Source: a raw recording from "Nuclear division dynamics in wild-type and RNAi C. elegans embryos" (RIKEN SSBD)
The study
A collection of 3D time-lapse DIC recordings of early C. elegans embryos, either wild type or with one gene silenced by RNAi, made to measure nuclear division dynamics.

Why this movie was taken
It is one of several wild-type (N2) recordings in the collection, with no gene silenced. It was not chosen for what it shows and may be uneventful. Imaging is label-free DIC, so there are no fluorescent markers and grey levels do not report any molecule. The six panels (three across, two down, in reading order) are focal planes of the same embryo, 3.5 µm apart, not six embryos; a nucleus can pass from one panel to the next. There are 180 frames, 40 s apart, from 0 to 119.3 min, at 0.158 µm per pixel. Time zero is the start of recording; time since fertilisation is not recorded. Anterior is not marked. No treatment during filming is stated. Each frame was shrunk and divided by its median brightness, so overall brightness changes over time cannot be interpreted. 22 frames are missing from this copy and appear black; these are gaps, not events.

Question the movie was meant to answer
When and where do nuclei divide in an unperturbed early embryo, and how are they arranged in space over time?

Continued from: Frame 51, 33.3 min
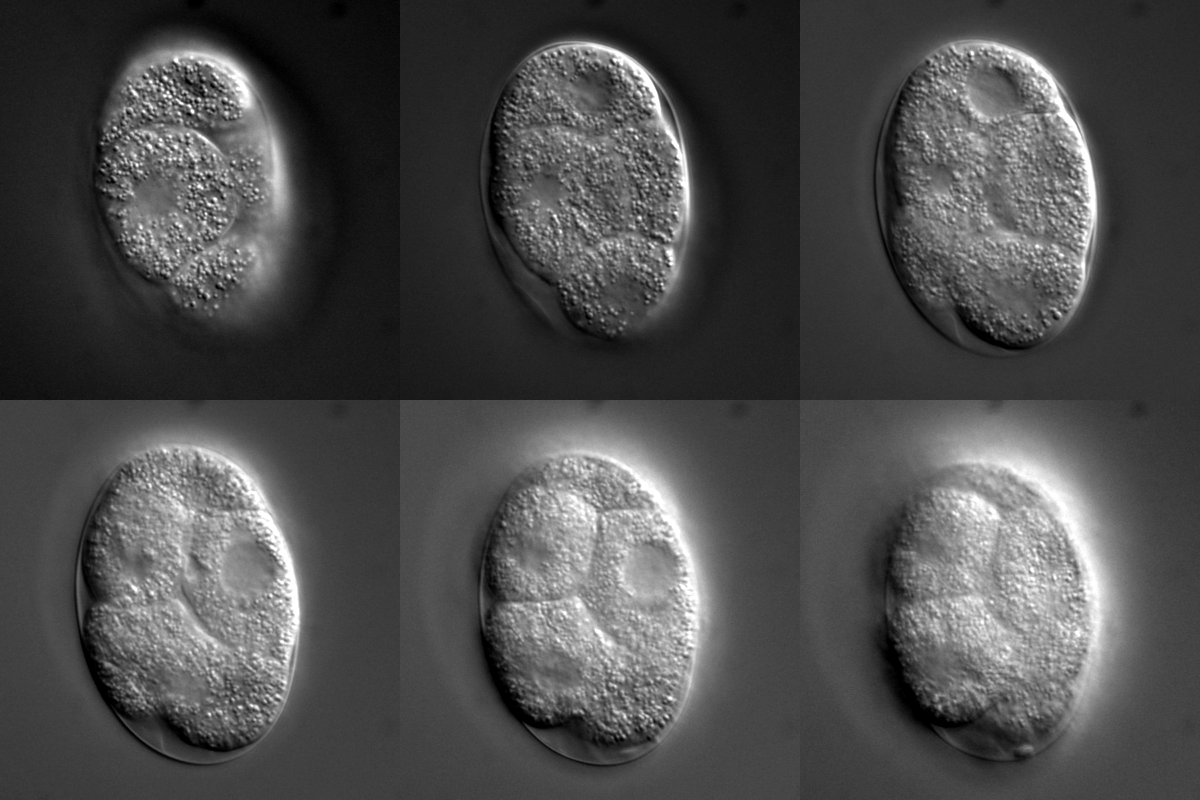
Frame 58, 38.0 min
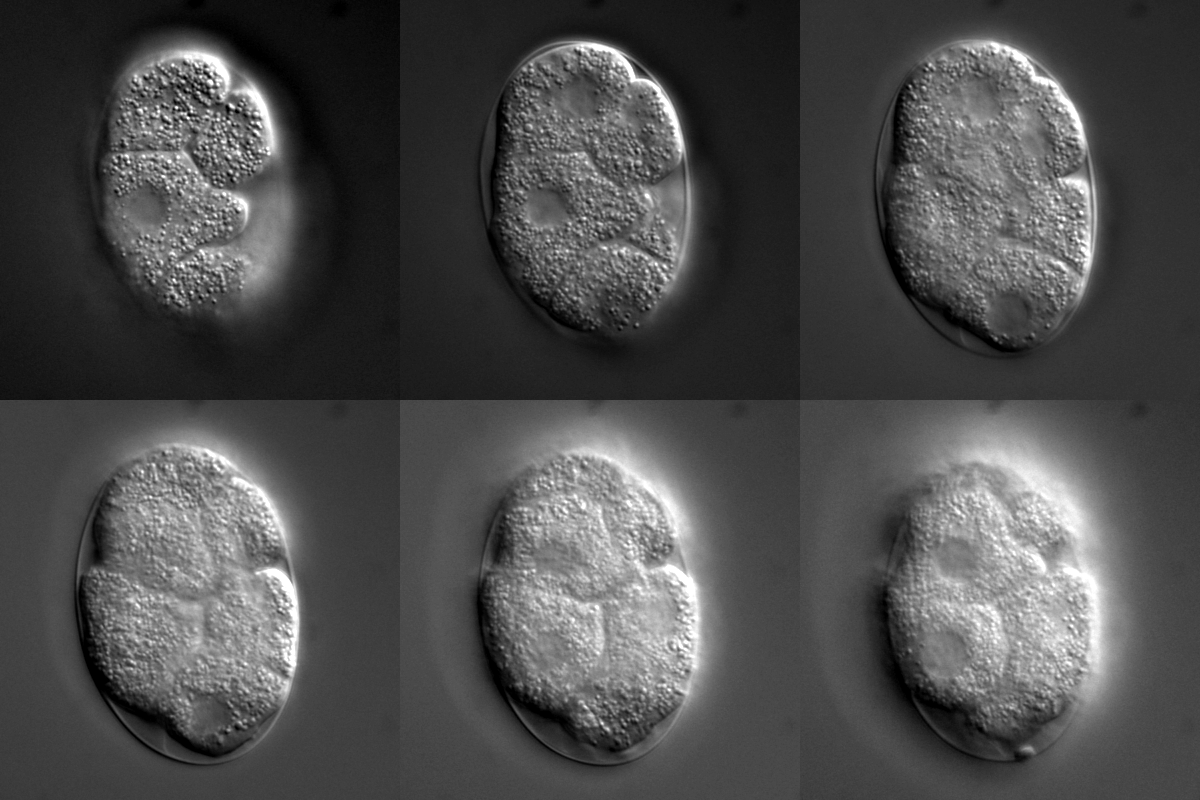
The four AB daughters have entered interphase, while EMS has gone through mitosis and is now cleaving. Nuclei became distinct in the AB daughters by about 36.0-36.7 min. They now occupy different depths: ABp's in the uppermost and deepest planes, ABa's in the middle and deepest. Both spindles therefore did divide the cells largely through depth, and the skewed left–right arrangement has persisted.

EMS kept a nuclear disc at 34.0 min but lost it by 36.0 min, so its envelope broke down roughly 2–5 min after those of ABa and ABp. Its clear region then lengthened along the anterior–posterior axis, and a furrow appeared on its free flank by 37.3 min. The notch is now deep, though the middle planes still show no complete partition. The half beside P2 should become E and the other MS. In other work, P2's Wnt (MOM-2) and SRC-1 signals orient this spindle and induce endoderm fate in E.

P2's nuclear outline has softened in the last 40–80 s, so it is probably approaching envelope breakdown, again last.

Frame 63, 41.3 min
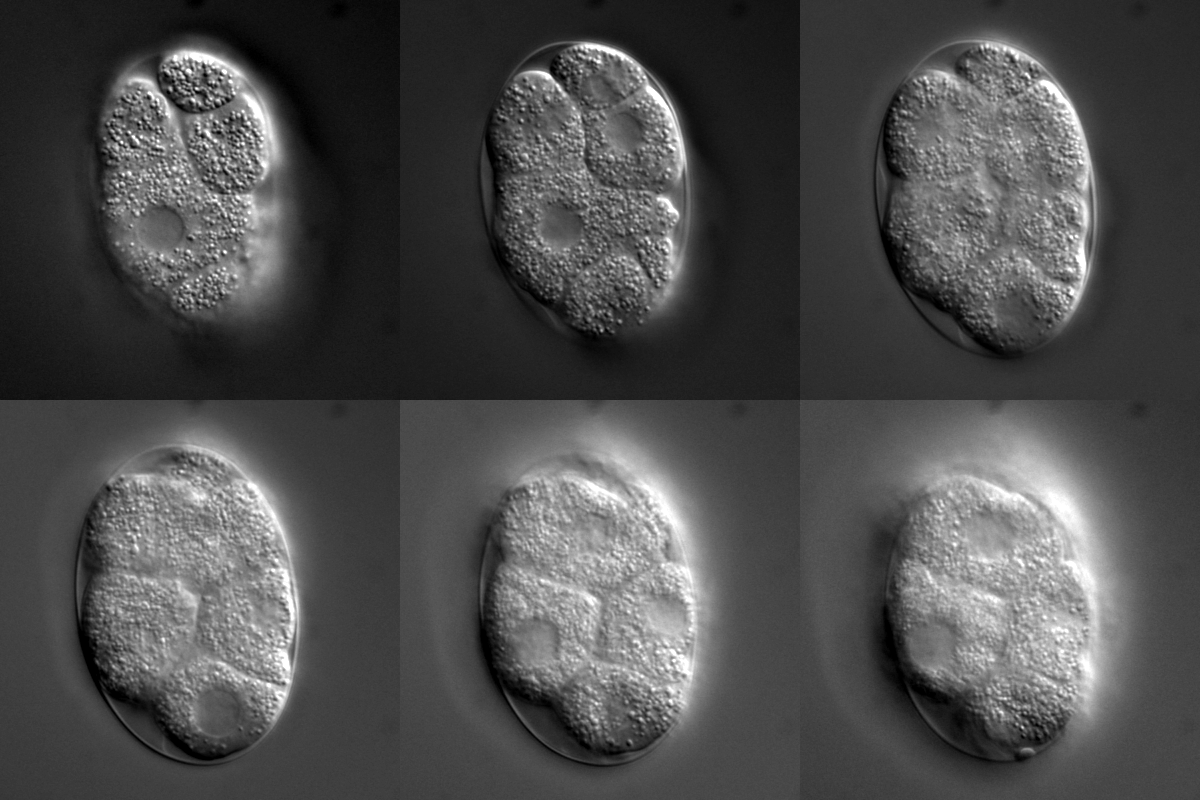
P2 has divided, the last cell of this round, while EMS's daughters return to interphase. P2's softened nucleus became irregular at 38.7 min and by 39.3 min had given way to an oblique clear spindle region. Its envelope therefore broke down about 7 min after those of ABa and ABp and 3–4 min after EMS's. A notch opened on the dorsal side of the posterior pole by 40.0 min. By 41.3 min a boundary separated a small posterior cap in the upper planes, probably P3, from a larger dorsal cell, probably C. The cap lies against EMS's posterior daughter, which fits the reversed polarity of P2 known from other work, where the germline daughter forms beside the E cell.

Between 39.3 and 41.3 min nuclei became distinct in E, beside the cap, and in MS, deeper and more anterior on the ventral flank. The notch between them flattened as rounded faces pressed together, consistent with finished cytokinesis and recovering adhesion.

The four AB daughters keep interphase nuclei. The deep posterior one, probably ABpr's, moved several micrometres toward the ventral side while the others moved less, so the right side repacked around P2's division; chiral cortical flow or pushing by the dividing cell could drive it.

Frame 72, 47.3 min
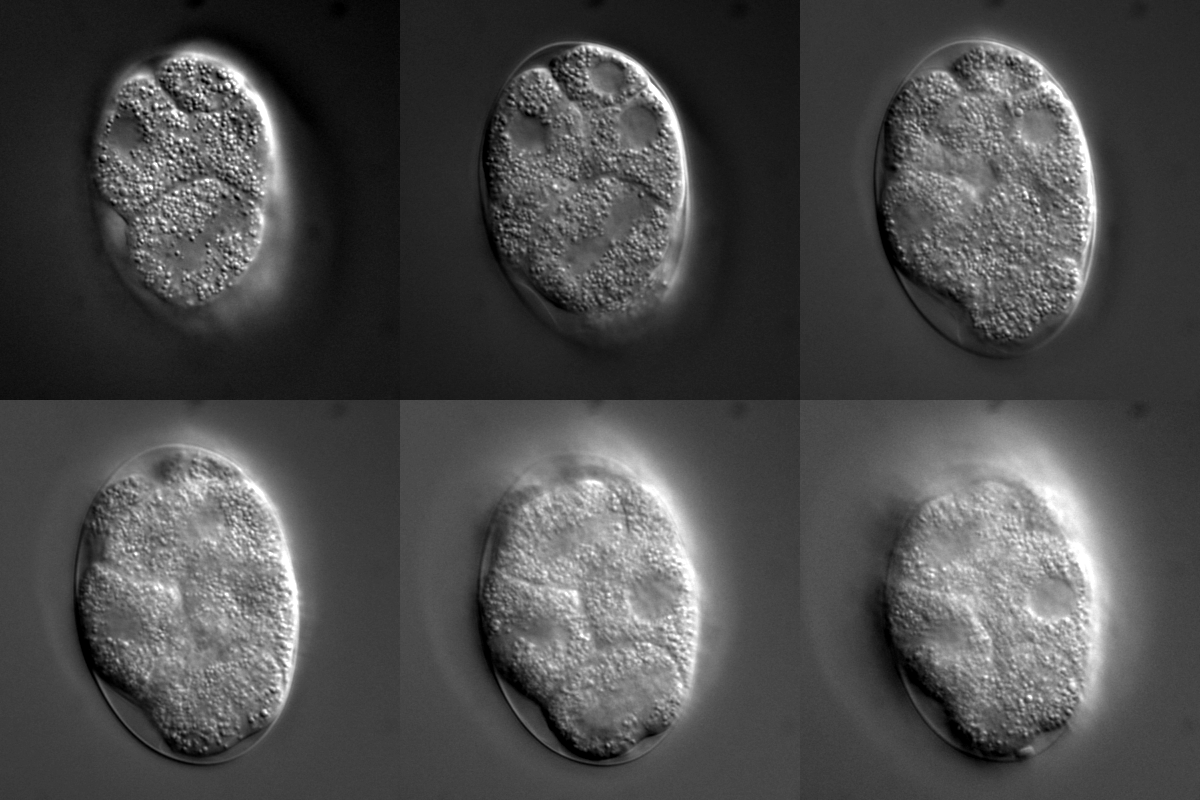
The AB daughters have entered their next mitosis together, while the slower lineages stay in interphase. The large upper cell (probably ABpl) kept a round nucleus at 45.3 min, had a blurred one at 46.7 min and now has an oblique, elongated clear spindle region, about 15 min after the previous AB envelope breakdown. The other three AB daughters' discs have become faint or irregular, consistent with breakdown, including that of ABal at the anterior end, which had grown broad by 44–45 min. No furrows are visible.

Four nuclei remain crisp: P3's in the posterior cap, C's on its dorsal side, E's on its ventral side and MS's deeper and more anterior on the ventral flank. P3's and C's nuclei only became distinct after about 42 min, so these cells are early in their cycle, and the lag between AB and the P1 descendants has widened.

Before mitosis, ABpl rounded and shifted toward the ventral flank, resembling the chiral ABpl movement known from other work and probably powered by cortical actomyosin.

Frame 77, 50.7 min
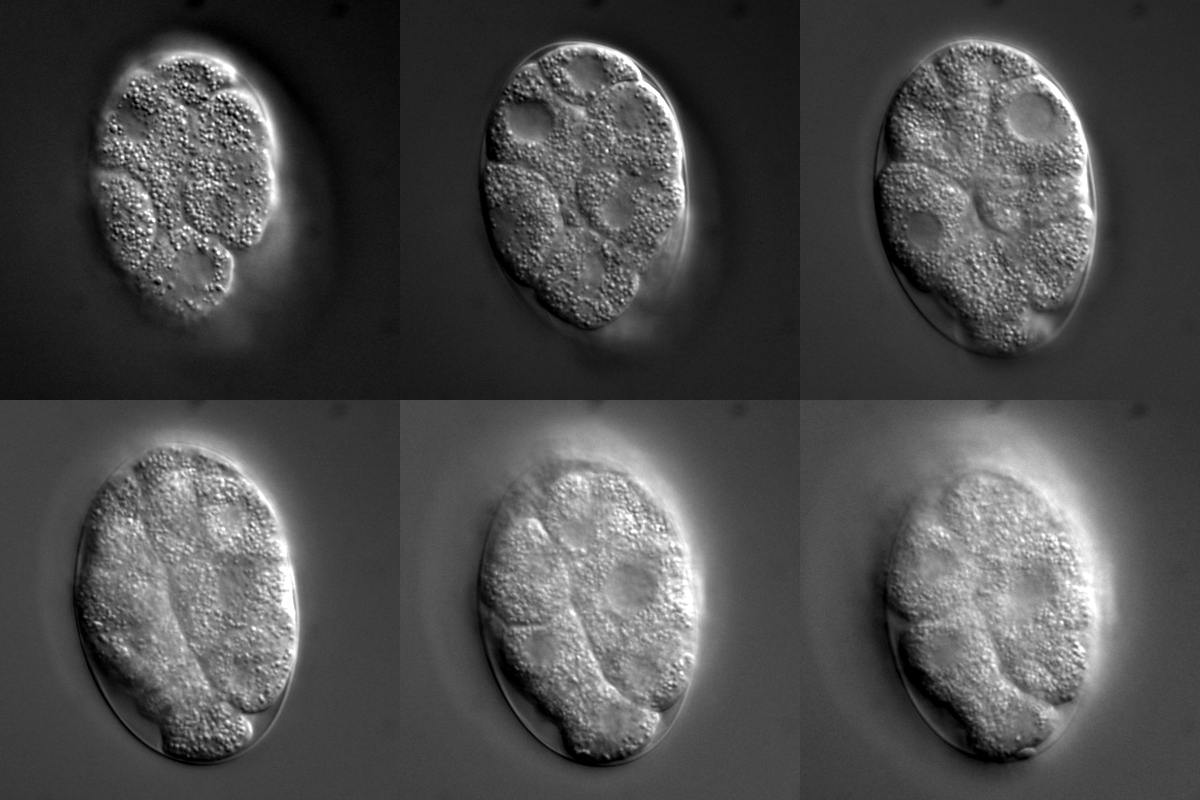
The four AB daughters have cleaved nearly together, taking the embryo from eight cells to about twelve, though not every AB granddaughter can be traced through the planes. ABpl elongated obliquely by 48.0 min, then separated into two rounded lobes by 48.7–49.3 min, one toward the ventral flank and one more anterior. Over the same 40–80 s, boundaries or clefts split the deep dorsal cell and the anterior cells. Such synchrony fits their shared inherited timing, with anaphase spindles probably positioning RhoA-driven contractile rings. By 50.7 min several AB granddaughters contain re-forming nuclei, and rounded faces have flattened into longer junctions, probably as cortical tension falls and adhesion spreads.

MS, E, C and P3 have not cleaved, extending the lineage delay. E's nucleus has enlarged and lies mainly one plane deeper. MS's nucleus remains broad but its outline has softened since 48.7 min, so MS may be nearing envelope breakdown; a slight focus shift could also soften it.

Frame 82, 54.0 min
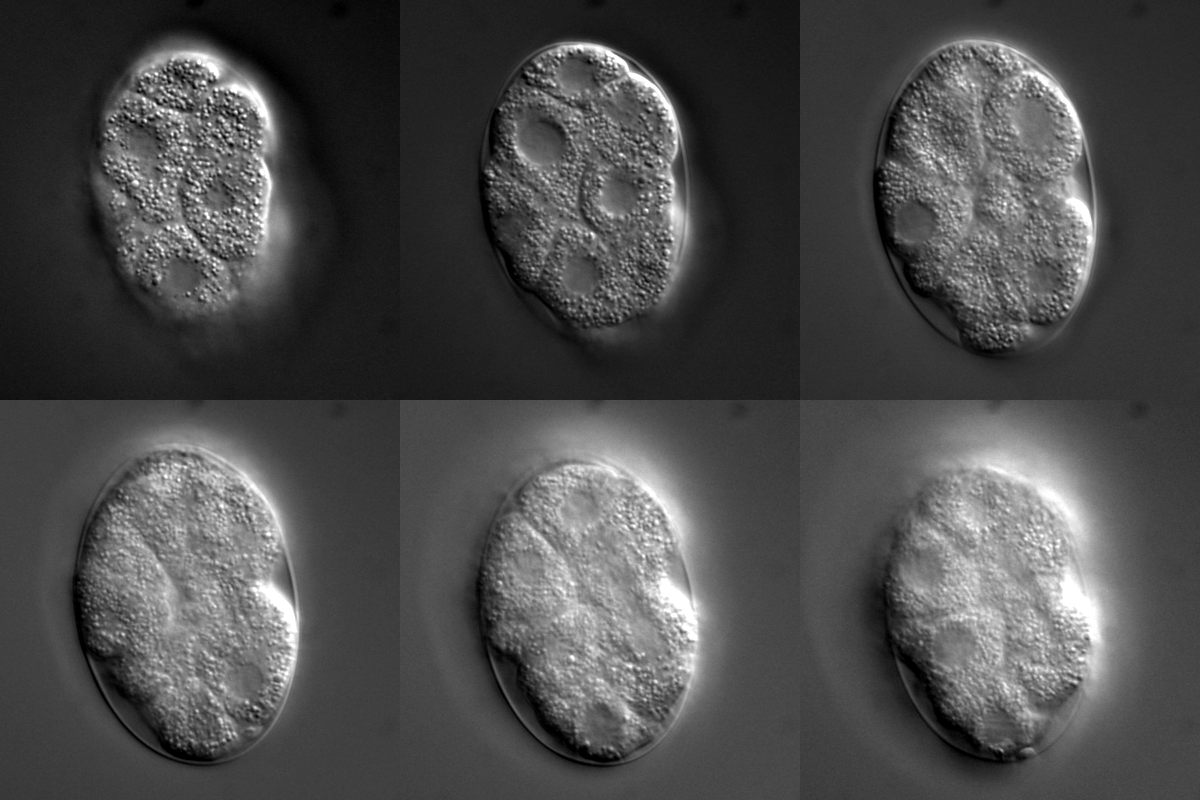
MS has entered mitosis after the AB cells and is now cleaving, so the lineage delay continues into this round. MS's broad nuclear disc faded between 51.3 and 52.7 min and gave way to a poorly bounded clear area, marking envelope breakdown about 5 min after the four AB daughters. This supports reading its softened outline at 50.7 min as the approach of mitosis. A notch appeared on MS's free ventral flank by 53.3 min and deepened sharply by 54.0 min, mainly in the deeper planes. Its position probably splits MS into MSa and MSp along the anterior–posterior axis, but no complete partition is visible.

E still has a nucleus, although its outline has softened since about 52.7 min, so E is probably next. C and P3 keep crisp nuclei. The AB granddaughters have settled into interphase: their nuclei became round and distinct in several planes, presumably through nuclear import, and the anterior cells flattened against one another.

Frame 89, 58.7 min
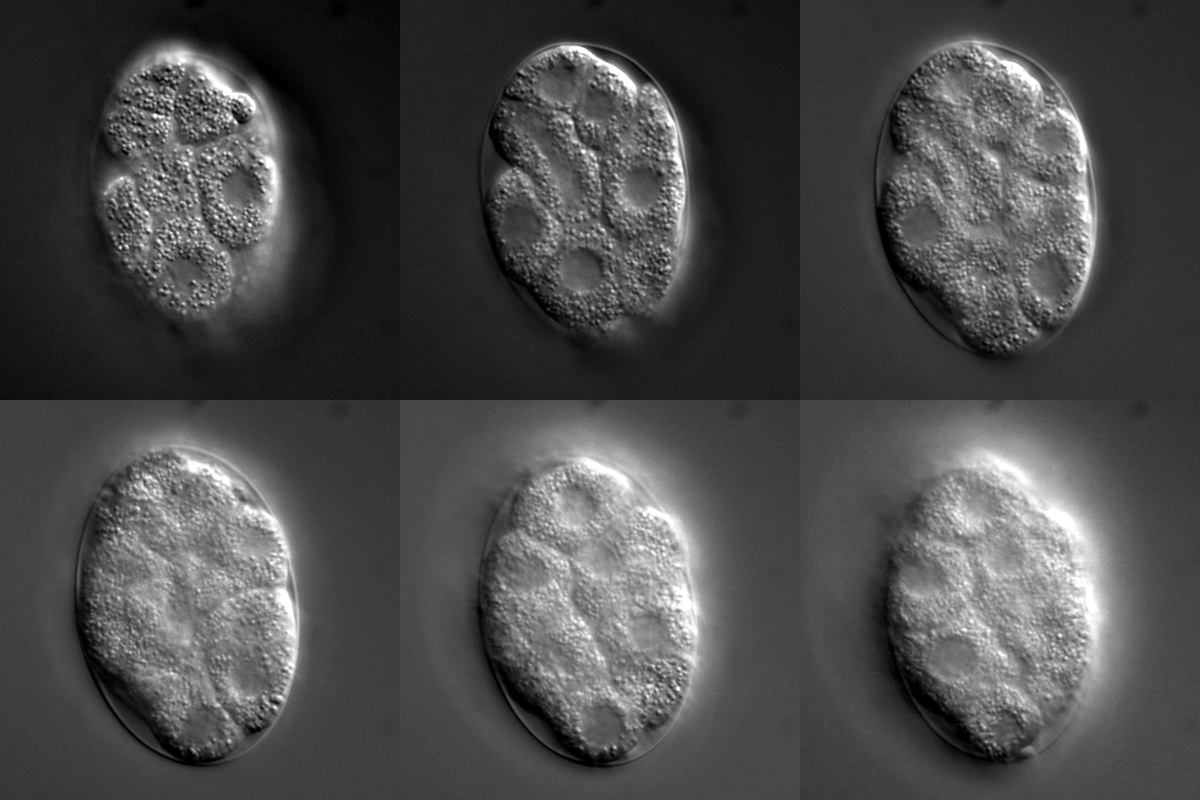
E has divided and C has now entered anaphase, so the slow lineages follow AB one after another. E's nucleus lost its outline by 54.7 min and was replaced by an oblique clear region, putting breakdown about 7–8 min after the AB daughters' and 2 min after MS's. A notch opened in E's free ventral margin by 55.3 min, and by 56.0 min two cells with re-forming nuclei were apart: one against P3 in the upper planes, probably Ep, and one more anterior on the ventral flank, probably Ea. MS's furrow deepened until about 55.3 min, then its notch narrowed as boundaries and nuclei appeared, consistent with completed cytokinesis.

C's large nucleus, still sharply outlined at 55.3 min, became irregular by 56.0 min and gave way to an oblique clear spindle region by 57.3 min, 9–10 min after the AB daughters and 4–6 min after MS. The region then lengthened rapidly toward the anterior, probably through spindle elongation and cortical dynein pulling. C itself changed from rounded to elongated, wedging between two AB granddaughters as a notch opened at its dorsal margin; I see no complete partition. P3 remains undivided, and the AB granddaughters keep interphase nuclei.

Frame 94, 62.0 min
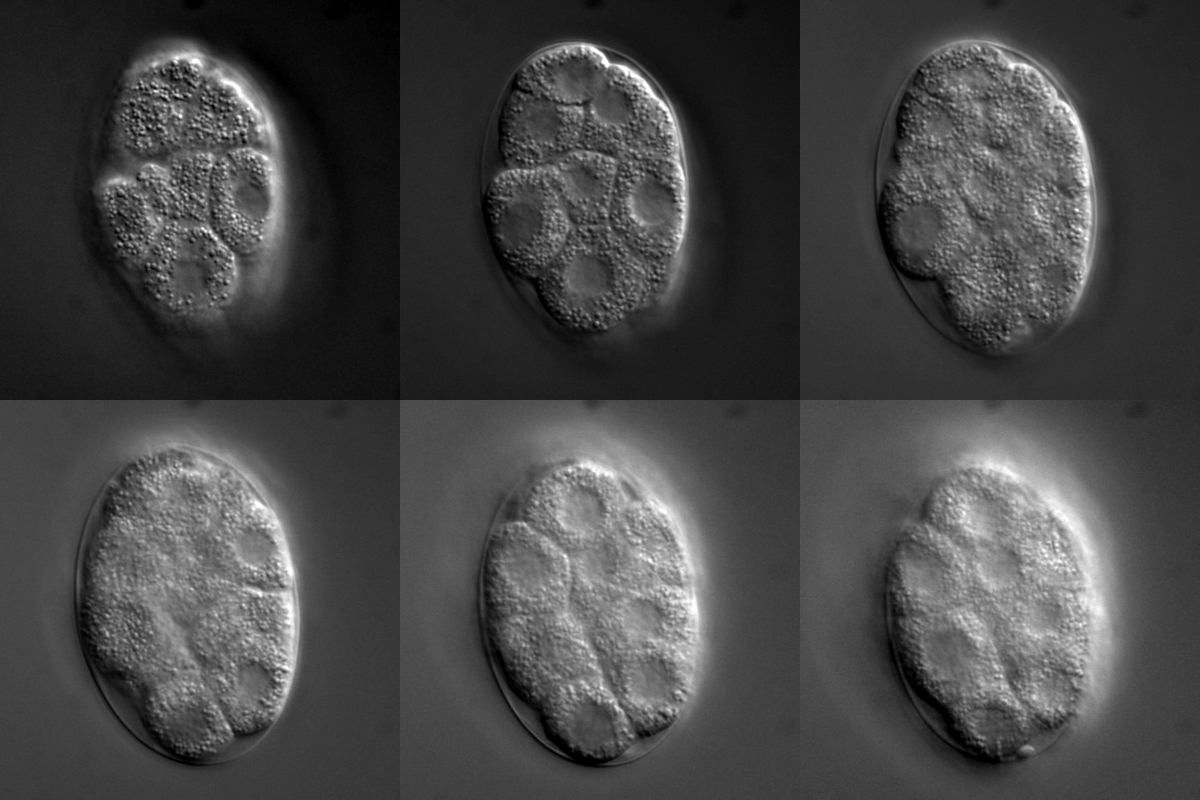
C has completed cytokinesis while the AB granddaughters move through late interphase. By 60.0 min a boundary crossed its formerly continuous, elongated cell in the second plane, and two nuclei had begun to re-form, one next to P3 (probably Cp) and one wedged anteriorly between two AB granddaughters (probably Ca). The uppermost cleft between posterior and anterior cells also widened, then narrowed by 62.0 min as cells pressed back together, probably through falling cortical tension and renewed adhesion.

The AB granddaughters' nuclei have enlarged and most stay sharply outlined, so they have not broken down about 12 min after cleavage. A dorsal granddaughter has rounded outward, opening a groove beside its anterior neighbour, while an anterior ventral nucleus sank one to two planes; local cell sliding probably contributes, though slight rolling could too.

P3 shows no furrow, but its nuclear outline has softened, possibly heralding mitosis. The probable E daughters lie flatter against the ventral margin, with no clear ingression.

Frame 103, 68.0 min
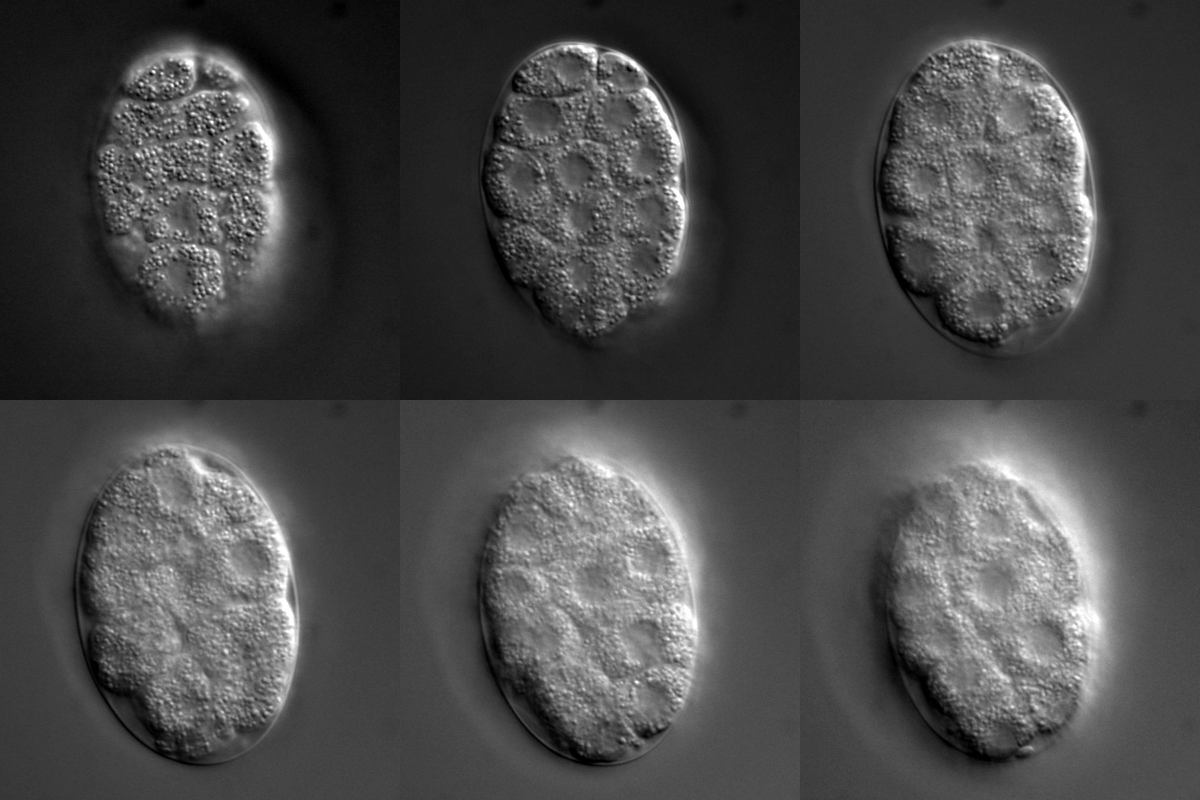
The AB granddaughters have completed a largely synchronous cleavage and P3 has divided alongside them, bringing the embryo to about 24 cells by inference, though I cannot trace every AB pair. AB nuclei lost definition between 62.6 and 64.0 min as flank cells rounded up, so envelopes broke down about 16–17 min after the previous AB round, a slightly longer cycle. A transverse notch had split a dorsal flank cell by 65.3 min. Separated spindle poles and RhoA-driven rings probably set these cuts.

At the posterior pole, P3's softened nucleus stretched into a clear band along the cap by 64.7 min, about 25 min after P2's breakdown, and a cleft divided the cap by 66.0 min. The larger dorsal half is probably D and the smaller one, beside the E daughters, the germline founder P4. In other work, the fast AB and slow P1 lineages reach 16 and 8 cells almost together, just before gastrulation (PMC10949086), which fits this timing.

The probable Ca, Cp, Ea and Ep keep their nuclei throughout, as do MS's daughters, on slower clocks. By 68.0 min the second plane holds many small, re-formed nuclei in smaller cells, as expected for cleavage without growth, and rounded faces have flattened. No cell has clearly left the surface.

